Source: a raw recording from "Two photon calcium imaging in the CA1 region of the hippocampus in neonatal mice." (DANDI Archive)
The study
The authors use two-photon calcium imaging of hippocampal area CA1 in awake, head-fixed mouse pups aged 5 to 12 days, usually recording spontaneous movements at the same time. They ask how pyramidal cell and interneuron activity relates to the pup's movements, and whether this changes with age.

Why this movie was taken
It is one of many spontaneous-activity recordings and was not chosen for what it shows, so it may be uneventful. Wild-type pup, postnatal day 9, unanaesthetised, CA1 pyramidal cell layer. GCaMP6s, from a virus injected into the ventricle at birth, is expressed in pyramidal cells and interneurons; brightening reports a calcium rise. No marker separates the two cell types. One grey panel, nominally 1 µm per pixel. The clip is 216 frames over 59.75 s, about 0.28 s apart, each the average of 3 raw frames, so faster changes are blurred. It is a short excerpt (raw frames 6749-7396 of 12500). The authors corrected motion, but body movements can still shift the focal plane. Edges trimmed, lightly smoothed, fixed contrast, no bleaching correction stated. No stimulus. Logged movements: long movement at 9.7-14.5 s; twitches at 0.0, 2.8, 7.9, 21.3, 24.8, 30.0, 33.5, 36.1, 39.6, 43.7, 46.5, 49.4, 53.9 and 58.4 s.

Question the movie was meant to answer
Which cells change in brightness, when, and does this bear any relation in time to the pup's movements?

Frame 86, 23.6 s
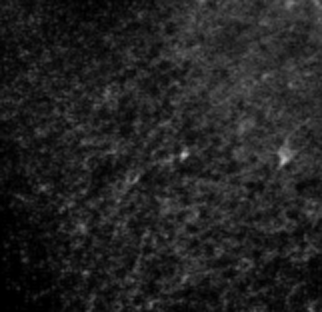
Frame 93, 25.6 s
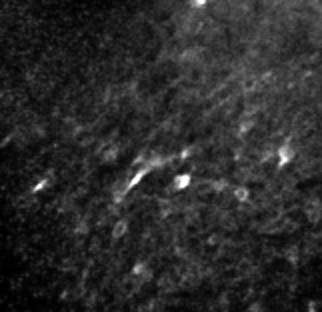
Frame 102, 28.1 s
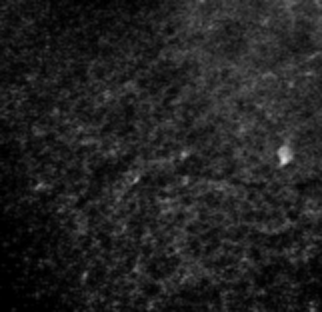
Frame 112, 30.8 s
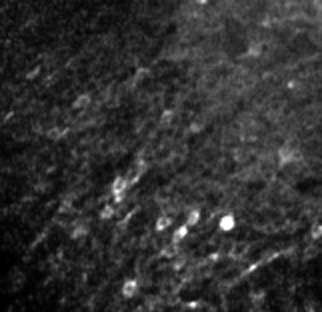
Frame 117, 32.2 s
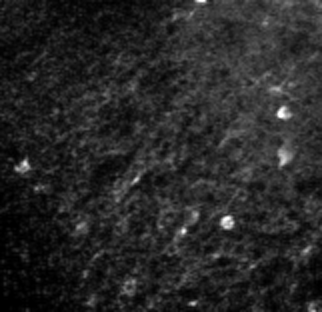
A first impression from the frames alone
One soma is active repeatedly outside the usual post-twitch window. Seen: a crescent-shaped or notched soma occupies the same position at 20.3 s (faint), 32.0-33.9 s (bright, then fading) and 57.8-59.8 s (bright, then fading). Its appearances fall about 1 s before the 21.3 s twitch, 2 s after the 30.0 s twitch with no further movement logged, and 0.6 s before the 58.4 s twitch. It is not obvious in the sampled frames of the large 25.6, 30.8 and 54.5 s events. The notes treat these as separate cells or events. Inference: it may receive internally generated input, or be suppressed during movement-related bursts. Three episodes are few.

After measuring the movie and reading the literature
Notched cell's fixed off-twitch timing not upheld
A brain cell that seemed to light up only away from the pup's twitches also lit up, more weakly, right after three of them (3 of 6 episodes), so this one-minute clip gives no reliable sign that its timing is special.

The deciding test, a movement-triggered average over the whole session, could not be run on this 59.75 s excerpt, so the verdict covers one cell and six transients.

The cell is real. A crescent-shaped soma at about (282, 113) px brightens at 20.0, 32.0 and 57.5 s, in the same place and shape. Image correlation dips at nearly all logged movements but not before these three episodes, so large unlogged movements are unlikely. Sharpness does fall somewhat into the 57.5 s episode, but the two large events rise fast and decay with constants of 0.9-1.0 s, as calcium signals would.

The claimed preference for times outside the post-twitch window is not upheld. Reading every frame reveals three weaker appearances of the same crescent, near 37.0, 40.0 and 54.5 s, within 1 s after the twitches at 36.1, 39.6 and 53.9 s. So 3 of 6 transients follow a twitch. Matches this strong after twitches occur at only 0.1-0.5% of 2,228 other places. The 54.5 s event is the least secure, being one frame beside image motion. Circular shifts give no departure from chance: 4 of 6 within 2 s after movement at 61% coverage (p 0.79) and 3 of 6 in the 1.6 s before movement (p 0.41). Dropping the doubtful event, keeping only the four strongest, or adding fainter frames does not change this. The 32.0 s onset, 1.96 s after a twitch, lies inside the authors' own 2 s window.

Measurements against this reading: the two largest transients are both more than 1.5 s after a twitch; off-twitch transients are larger (mean 102 against 36, exact p 0.10); the three reported episodes all precede a movement within 1.6 s (p 0.07, selected afterwards); the long movement gave no response, though sharpness was then low; and the field overall favours the post-movement window (76% against 60%, p 0.02). A moderate preference remains possible.

Could the processing have produced it? The finding arose from reading sampled stills. Three-frame averaging blurs onsets by about 0.28 s, which matters for the borderline 32.0 s onset, and clipping affects the two large peaks. The excerpt leaves too few events.

Untested are cell type, internal drive and movement-related suppression. The nearest paper opened, PMC9363116, already reports that around P9 CA1 cells shift away from movement, immobility-associated cells increase, and activity rises about 1 s before movement at P12. What remains new is only this cell's description. The best reading is an ordinary sparse neuron with mixed timing.

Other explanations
1. True preference for immobility, or weaker responses after twitches (about 12%). For: the two largest transients are off-window, off-twitch transients are larger (p 0.10), there was no detected response in the long movement, and the paper reports immobility-associated cells increasing around P9. Against: 3 of 6 transients follow twitches within 1 s, and no timing test reaches significance. Low sharpness weakens the silence.

2. Neighbouring cells merging at this position (about 2% for the reported episodes). Against: crescent correlation 0.88-0.99 at a fixed place. Neighbours do contaminate a simple window or annulus at 34 and 40 s.

3. Focal shift rather than calcium (about 4% for the reported episodes). Against: image correlation is flat (0.76-0.80) around 20.0, 32.0 and 57.5 s, and the two large events rise fast and decay with constants of 0.9-1.0 s. For: sharpness falls from 0.071 to 0.060 into 57.5 s, as the field-wide event starts, and image correlation is lower around 40.0 s (0.69-0.77) and just after 54.5 s (0.64). The one-frame 54.5 s event is the most exposed.

4. Unlogged movements before the off-twitch events. Against: image-correlation dips accompany nearly all logged movements, and none precedes the three episodes. Movements too small to shift the image are not excluded.

5. Inhibitory cell type, or internally generated input. Cannot be tested: no marker, no input recording.

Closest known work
Nearest: PMC9363116 (opened). Same dataset, region, age range and indicator. It reports immobility-associated cells rising around P9, and a pre-movement rise at P12. It differs in being population statistics over whole sessions. What is left as new here: only the description of one cell's six transients, with no established rule.

PMC10217913 (opened, passages): neonatal rat early sharp waves. Somatosensory stimulation evoked events like spontaneous ones in about 33% of trials, so unreliable responses are expected. It differs in being electrophysiology, under urethane, in rat.

PMC11489827 (opened with a keyword search only, no match for movement terms): neonatal CA1 calcium imaging and synchrony; no movement relation retrieved.

PMC11082381 and PMC6374346 (not opened, search openings only): early sharp waves in neonatal rats.

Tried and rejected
- Circular ROI with annulus subtraction: the annulus is contaminated by neighbours at 29, 34 and 40 s. Replaced by a crescent mask and template correlation.
- First template window: correlation only 0.51-0.59 around 40 s, because the neighbour lay inside it. With the neighbour excluded it is 0.89-0.92.
- A new transient at 33.9 s: rejected as decay resuming after a motion dip.
- Weak events as chance matches: tested at 2,228 other places, 0.1-0.5%.
- Unlogged movement: no image-correlation dip before the three episodes.
- The event detector found this soma at 20.0, 32.0, 40.0, 54.2 and 57.5 s and missed the slow 37 s rise. It is probably too permissive in the two other P9 movies, so their counts are not used as rates.
- My first report said sharpness did not fall at 57.5 s. It does fall (0.071 to 0.060); corrected.
- Whole-session movement-triggered average: not possible with the clip.

